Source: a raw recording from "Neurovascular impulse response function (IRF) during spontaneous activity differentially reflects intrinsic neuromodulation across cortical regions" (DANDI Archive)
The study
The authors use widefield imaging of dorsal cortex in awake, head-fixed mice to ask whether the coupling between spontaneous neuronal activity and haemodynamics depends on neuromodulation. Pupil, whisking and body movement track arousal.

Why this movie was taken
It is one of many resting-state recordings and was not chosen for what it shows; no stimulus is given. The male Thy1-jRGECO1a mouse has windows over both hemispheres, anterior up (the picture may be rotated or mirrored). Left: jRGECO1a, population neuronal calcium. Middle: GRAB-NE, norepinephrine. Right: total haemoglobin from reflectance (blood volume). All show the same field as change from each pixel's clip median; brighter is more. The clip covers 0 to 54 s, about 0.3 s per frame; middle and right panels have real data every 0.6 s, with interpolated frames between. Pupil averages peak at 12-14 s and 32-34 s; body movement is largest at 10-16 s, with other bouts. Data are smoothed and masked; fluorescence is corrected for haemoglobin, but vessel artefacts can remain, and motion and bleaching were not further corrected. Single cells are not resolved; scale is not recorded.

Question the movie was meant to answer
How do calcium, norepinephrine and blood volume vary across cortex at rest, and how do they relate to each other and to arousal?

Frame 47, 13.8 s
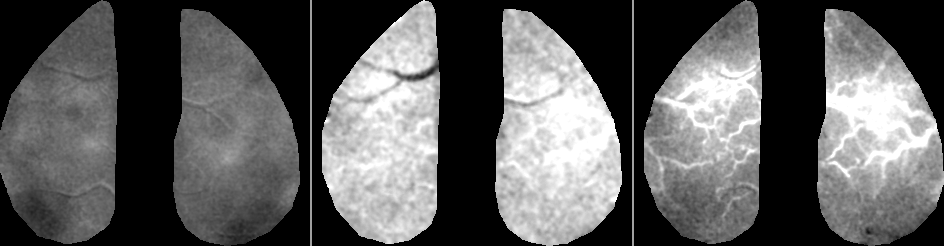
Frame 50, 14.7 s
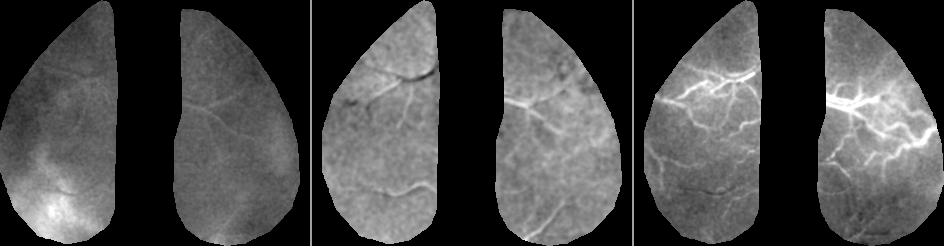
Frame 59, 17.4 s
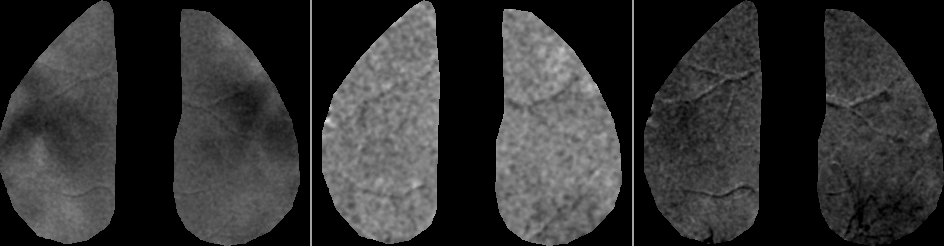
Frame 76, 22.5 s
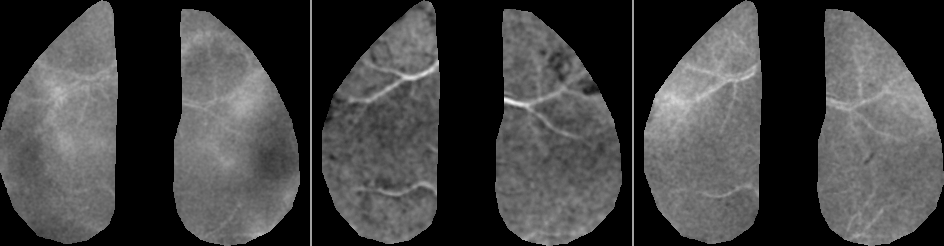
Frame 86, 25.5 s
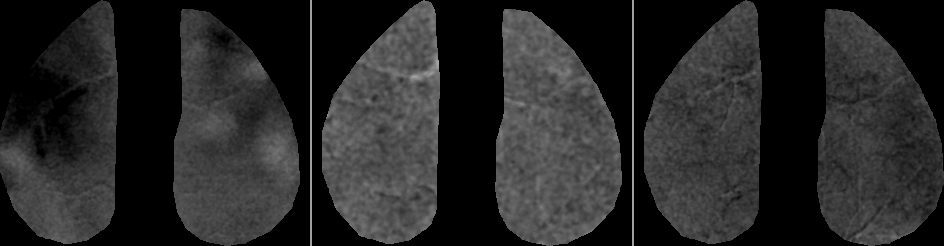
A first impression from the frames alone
Posterior cortex repeats a silence-then-one-sided-activation sequence after each sensorimotor surge at a pupil peak. Seen: after the sensorimotor surge ends, posterior patches are the dimmest or among the dimmest cortex (13.8 s, deeper on one side; 33.6 s, both sides). Within about a second the posterior pole of the same hemisphere lights up (14.4-16.2 s and 34.5-36.0 s, with an off phase at about 35.1-35.4 s), with little response opposite. Both activations are followed by local blood filling. Earlier notes described the one-sidedness; the added point is that the patch that activates is the one just silenced. Inference: this could be rebound from inhibition or thalamic hyperpolarisation, visual input after an eye movement or as movement stops, or a stereotyped handover from sensorimotor to visual networks as arousal passes its peak. A weaker posterior brightening in the same hemisphere at 38.4 s suggests it may not be restricted to pupil peaks. With two events, chance is possible.

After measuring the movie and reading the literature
Left-dominant visual cortex pulses after two arousal surges
In one 54-second movie of one mouse, the back of the cortex dimmed on both sides after each of two large activity surges and then brightened in abrupt pulses, much more strongly on one side, but 12 other surge ends in two two-sided movies did not clearly repeat this and its cause could not be tested.

What could not be tested comes first. The cause needs eye position, lid and paw video, darkness and mapped visual areas; none is available. Repeatability needs the full runs; only 54 s clips are. The test that could be run, all surge ends in the three bilateral movies, went mostly against a general sequence: 2 of 4 in this clip, 0 of 5 in the same mouse's other clip, and 0 clear plus 1 partial of 7 in another mouse.

What is seen: two large sensorimotor surges coincide with pupil maxima. As each ends, posterior cortex dims on both sides, and within a second the posterior pole drawn on the left brightens far more than its mirror patch. The difference exceeds 2.5% in 11 of 181 frames, all in these two episodes. The two maps match (r = 0.91), and local blood volume follows by about a second.

Three qualifications. The right side joins weakly in 7 of 10 active frames and follows the left at r = 0.7, so this is left-dominant, not strictly one-sided. The first trough is barely below the clip median. The second activation is a series of pulses returning to trough level.

The patch that activates does overlap the patch that dimmed (58-59%, chance 30%), but parts of one visual territory would do so anyway. Rebound is not supported in this clip: 3 of 13 left minima below -1% preceded a rise of 3% or more, all in one episode, and 0 of 10 right minima did. Against my reading, three posterior activations in Thy1_302 also followed dips, though its deepest trough did not give one.

My reading is a bilateral post-arousal fall, as in PMC5883328, with visual or eye-related pulses on top. Saccade responses in mouse V1 (PMC9534749) and less bilateral monocular V1 (PMC6510533) make this plausible. Weak right co-activation and eye shielding in a related rig (PMC11177117) count against a simple monocular light cause. Shift tests gave p = 0.066 and 0.039, chosen afterwards, so chance stays open.

Could processing have made it? Median subtraction sets the zero, so 'trough' means below the clip median, not silence. Calcium is every third 10 Hz frame, so faster rhythms (around 3-5 Hz, from general knowledge) could alias into the apparent on-off pulses; their timing is uncertain. Haemoglobin correction might deepen dark patches. None readily explains a focal, left-dominant 5% rise with delayed blood filling, though choosing this 54 s excerpt may overstate how typical it is.

What is left as new is small: two left-dominant episodes in one clip.

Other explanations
1. Rebound from local inhibition or thalamic hyperpolarisation, about 0.12. For: same patch, within 0.3-0.6 s. Against: of 13 left minima below -1%, 3 were followed within 1.5 s by 3% or more, all three in event 2; of 10 right minima, none exceeded 2.0%; event 1's minimum is not that deep. Depth does not predict the next peak on the left (Spearman 0.27, p = 0.14) and goes the opposite way on the right (0.41, p = 0.02). In its favour elsewhere: in Thy1_302 three posterior activations (7.8, 7.7, 4.5%) came after dips of -2.1, -1.6 and -2.1% within 0.3-1.2 s, although its deepest trough (-4.0%) led to only 1.7%.
2. Lateralised sensorimotor-to-visual handover after arousal, about 0.15. For: 11 of 11 extreme frames fall within 3.9 s of a surge end (27% of the clip). Against: frames are not independent, only two episodes; circular-shift p = 0.066 or 0.039, post hoc; 0 of 12 clear in the other two bilateral movies.
3. Chance coincidence of ordinary unilateral activity, about 0.23. For: those failures, and asymmetries away from surges in other movies.
4. Artefact as the main cause, about 0.05. The remaining possibilities are below in the report: median subtraction, subsampling, haemoglobin correction.

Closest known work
Nearest: PMC5883328 (passages opened). Same: V1 depolarises then hyperpolarises with arousal. Differs: voltage imaging, no left-dominant activation afterwards. Left as new: only the left-dominant pulses after the fall, in two episodes of one clip.
PMC6510533 (passages opened). Same: ongoing activity is largely bilateral, less so in monocular V1; lateral stimuli give unilateral responses. Differs: detection task, no arousal sequence.
PMC9534749 (passages opened): visual and non-visual, direction-selective saccade responses in V1. Differs: single units, no widefield sequence; left-right asymmetry is my inference.
PMC10506534 (passages opened): saccade-responsive neurons across mouse visual cortex; same difference.
PMC11177117 (passages opened): rig by overlapping authors, eyes shielded from imaging light; it is a method, not this event.

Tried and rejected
Duplicate frames and saturation as causes: rejected. Trough depth as predictor: not supported. Troughs before posterior rises: main left 2/2, main right 1/3, other traces 1/5, 2/3, 2/4, 3/6, 4/5, 4/5, against about 0.45-0.56 by chance; inconclusive. Same test on all bilateral surge ends: run, mostly negative. Fine-scale contrast as a motion test: not decisive. A check failed on array width and was rerun as a check. Corrected after review: the 24.9 s rise in Thy1_302 does have a -1.6% dip 1.2 s earlier, and 'one-sided' became 'left-dominant'. Not possible here: eye, lid and paw video, darkness, retinotopic map, full run.

